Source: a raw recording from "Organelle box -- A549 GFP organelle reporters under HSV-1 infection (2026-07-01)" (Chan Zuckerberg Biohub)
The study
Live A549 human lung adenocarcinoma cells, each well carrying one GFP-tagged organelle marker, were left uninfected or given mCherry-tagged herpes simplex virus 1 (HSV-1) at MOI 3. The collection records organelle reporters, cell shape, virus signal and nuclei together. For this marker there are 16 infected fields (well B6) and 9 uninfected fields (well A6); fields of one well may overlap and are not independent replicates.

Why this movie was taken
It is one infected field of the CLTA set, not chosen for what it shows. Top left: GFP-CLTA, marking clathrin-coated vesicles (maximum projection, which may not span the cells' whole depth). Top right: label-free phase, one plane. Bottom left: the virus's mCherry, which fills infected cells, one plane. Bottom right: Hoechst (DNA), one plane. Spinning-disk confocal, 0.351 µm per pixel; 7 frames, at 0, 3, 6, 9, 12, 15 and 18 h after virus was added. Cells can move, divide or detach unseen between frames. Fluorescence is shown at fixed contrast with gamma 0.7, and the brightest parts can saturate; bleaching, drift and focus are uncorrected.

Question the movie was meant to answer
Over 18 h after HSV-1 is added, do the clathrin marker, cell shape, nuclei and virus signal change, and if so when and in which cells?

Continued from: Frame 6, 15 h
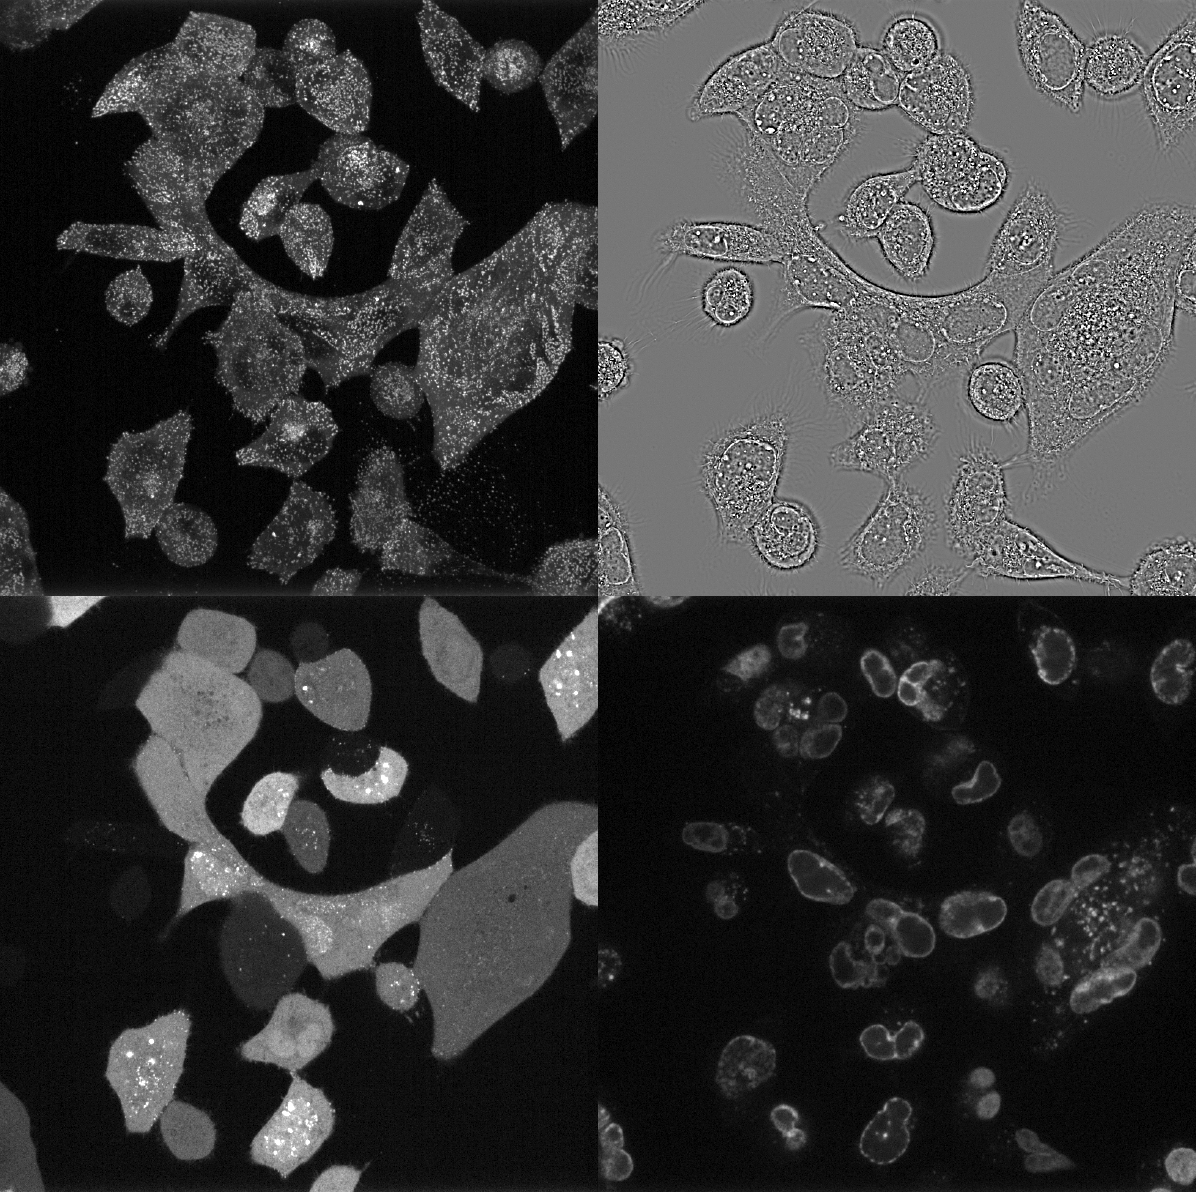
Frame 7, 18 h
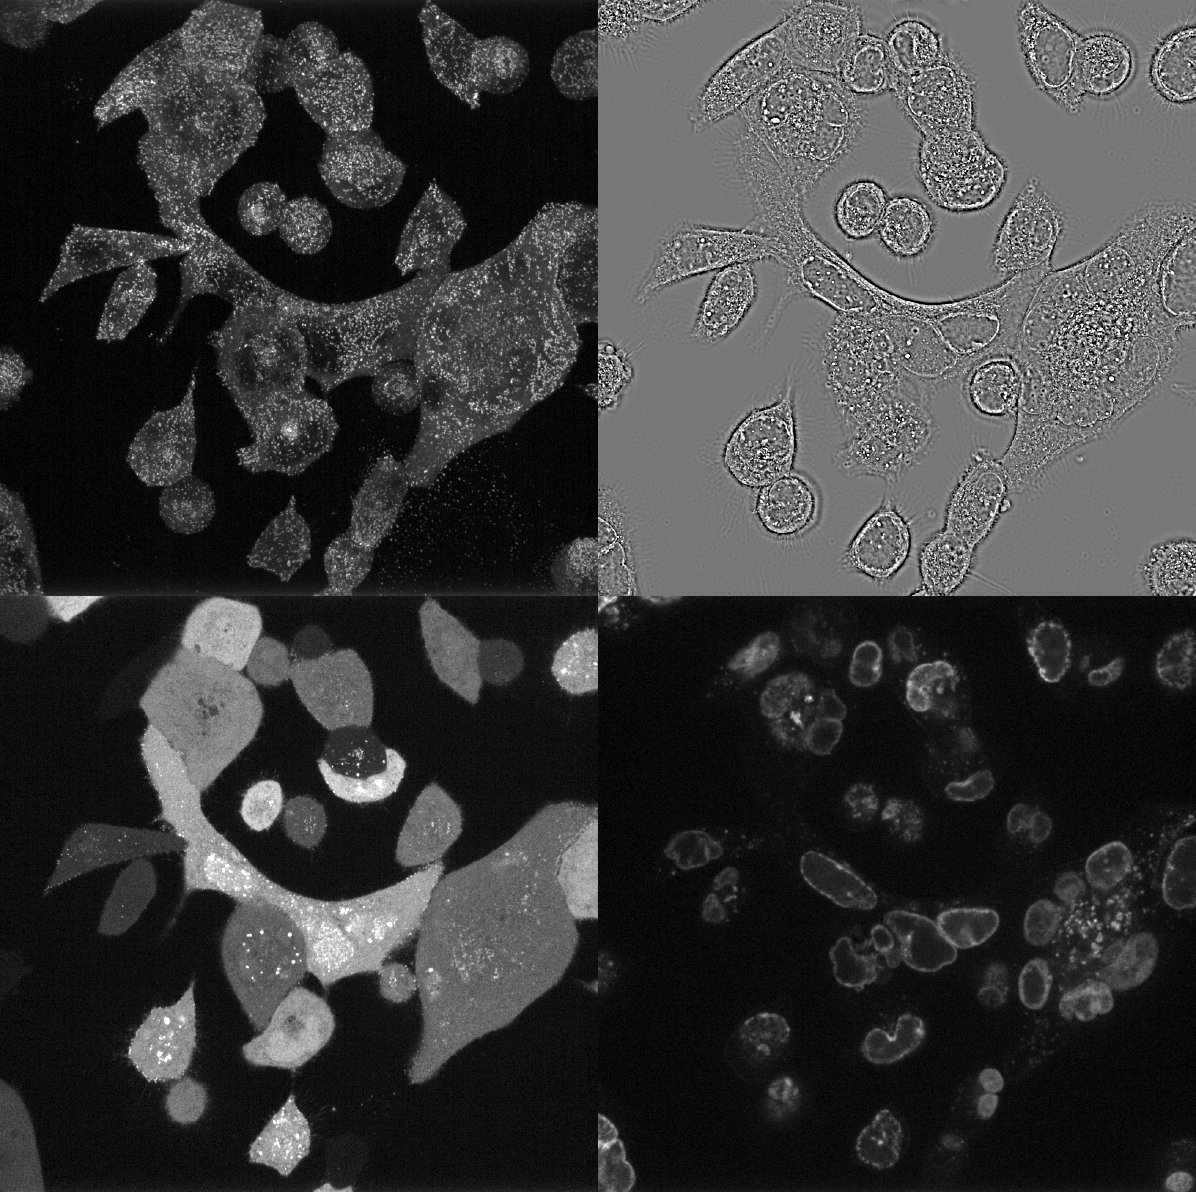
Late infection is catching up in the lagging cells. The triangular cell beside the giant, which at 15 h held mCherry puncta but little fill, now fills with reporter, so its puncta may have marked early local production. The left elongated cell, its rounded neighbour and the cell below the joined body also brighten, the last with a ring of large puncta around its nuclei. In the joined body, grains now cover all three chromatin-rimmed nuclei; similar grains appear over some of the giant's nuclei and between them, suggesting its assembly phase has begun.

The joined body has brightened further while the large upper cell has stayed level, leaving a clear mCherry step between them, as expected of two cells that keep separate cytoplasm despite long contact.

Adhesion keeps shifting. Several strongly infected cells have contracted or rounded, while the left pair re-spread. Many of the clathrin puncta on the bare substrate lie where they were at 15 h, within the footprint vacated since 6-9 h, so they outlast the cell body by hours. Clathrin coats persist even in the brightest cells; juxtanuclear clusters loosen in some and stay compact in one lower infected cell. At 18 h, infection has not visibly abolished this pathway, though uptake and sorting were not measured.

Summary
HSV-1 uses A549 nuclei to express its genes and replicate, while clathrin coats persist at the plasma membrane and, probably, the Golgi and endosomes. At 0 h no cell showed viral expression, and at 3 h one cell had at most a trace. By 6 h the epithelial island had pulled apart into contracted cells with retraction fibres, mCherry faintly filled at least five of them, and nuclear Hoechst had dimmed. At 9 h expression was clear but uneven, and Hoechst began to collect at the rims of several infected nuclei, probably as viral replication compartments displaced chromatin. By 12 h expression was widespread, and three neighbours that differed in mCherry at 9 h had become one continuous body with about three nuclei, suggesting fusion. From 15 to 18 h its nuclei filled with mCherry grains, perhaps sites of viral assembly, while lagging cells caught up. The giant multinucleate cell already had its many nuclei at 0 h, so HSV-1 need not have made it. Clathrin puncta persisted throughout.

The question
Largely yes for virus, shape and nuclei; unclear for clathrin. Virus signal is absent at 0 h, doubtful in one cell at 3 h, faint in several at 6 h, established at 9 h, and in most but not all cells by 18 h; uninfected fields stay dark. Shape changes broadly by 6 h: cell cover falls from 77% to 59%, then 47% at 9 h. Two other infected fields also retract, while three uninfected fields spread to 91-99% by 18 h. Retraction therefore goes with the infected well, though one well of each kind cannot exclude a well effect, many cells retract before they show mCherry, and some rounding reverses. Nuclear Hoechst drops by 6 h far more than in uninfected fields, partly perhaps through focus, and rims appear in many strongly positive cells from 9 h, clearest at 15 and 18 h. Clathrin puncta persist. Many compact juxtanuclear clusters loosen or weaken while uninfected cells mostly keep theirs, but the response is inconsistent and field-wide measures do not separate it from changes in thickness or focus. That needs cell-by-cell measurement.

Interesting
1. The giant cell, and perhaps a neighbour, left clathrin puncta on vacated substrate, a few at 6 h and about 200 by 9 h; many stayed in place to 15 and 18 h. They may be long-lived flat clathrin lattices, which in other cells sit with integrin αvβ5 adhesions (PMC10225744), in torn membrane remnants. Their persistence is clear, their nature unsure. Membrane dye, AP2 and integrin β5 labelling with fast TIRF imaging, in infected and uninfected cells, would test this.

2. The giant cell was only faintly positive at 12 h, and nuclear grains appeared by 18 h. Its large volume may dilute reporter, or infection may have started late, perhaps by fusion with a positive neighbour. The lag is fairly clear, the cause is not. Frequent imaging, total mCherry per cell and a fusion-blocking gB or gH antibody would separate these.

3. At 15 and 18 h a bright infected cell curves around a rounded, dim cell that contains puncta. This could be partial engulfment, virus transfer or simple overlap; confidence is low. Z-stacks with a membrane label, plus capsid staining, would distinguish them.

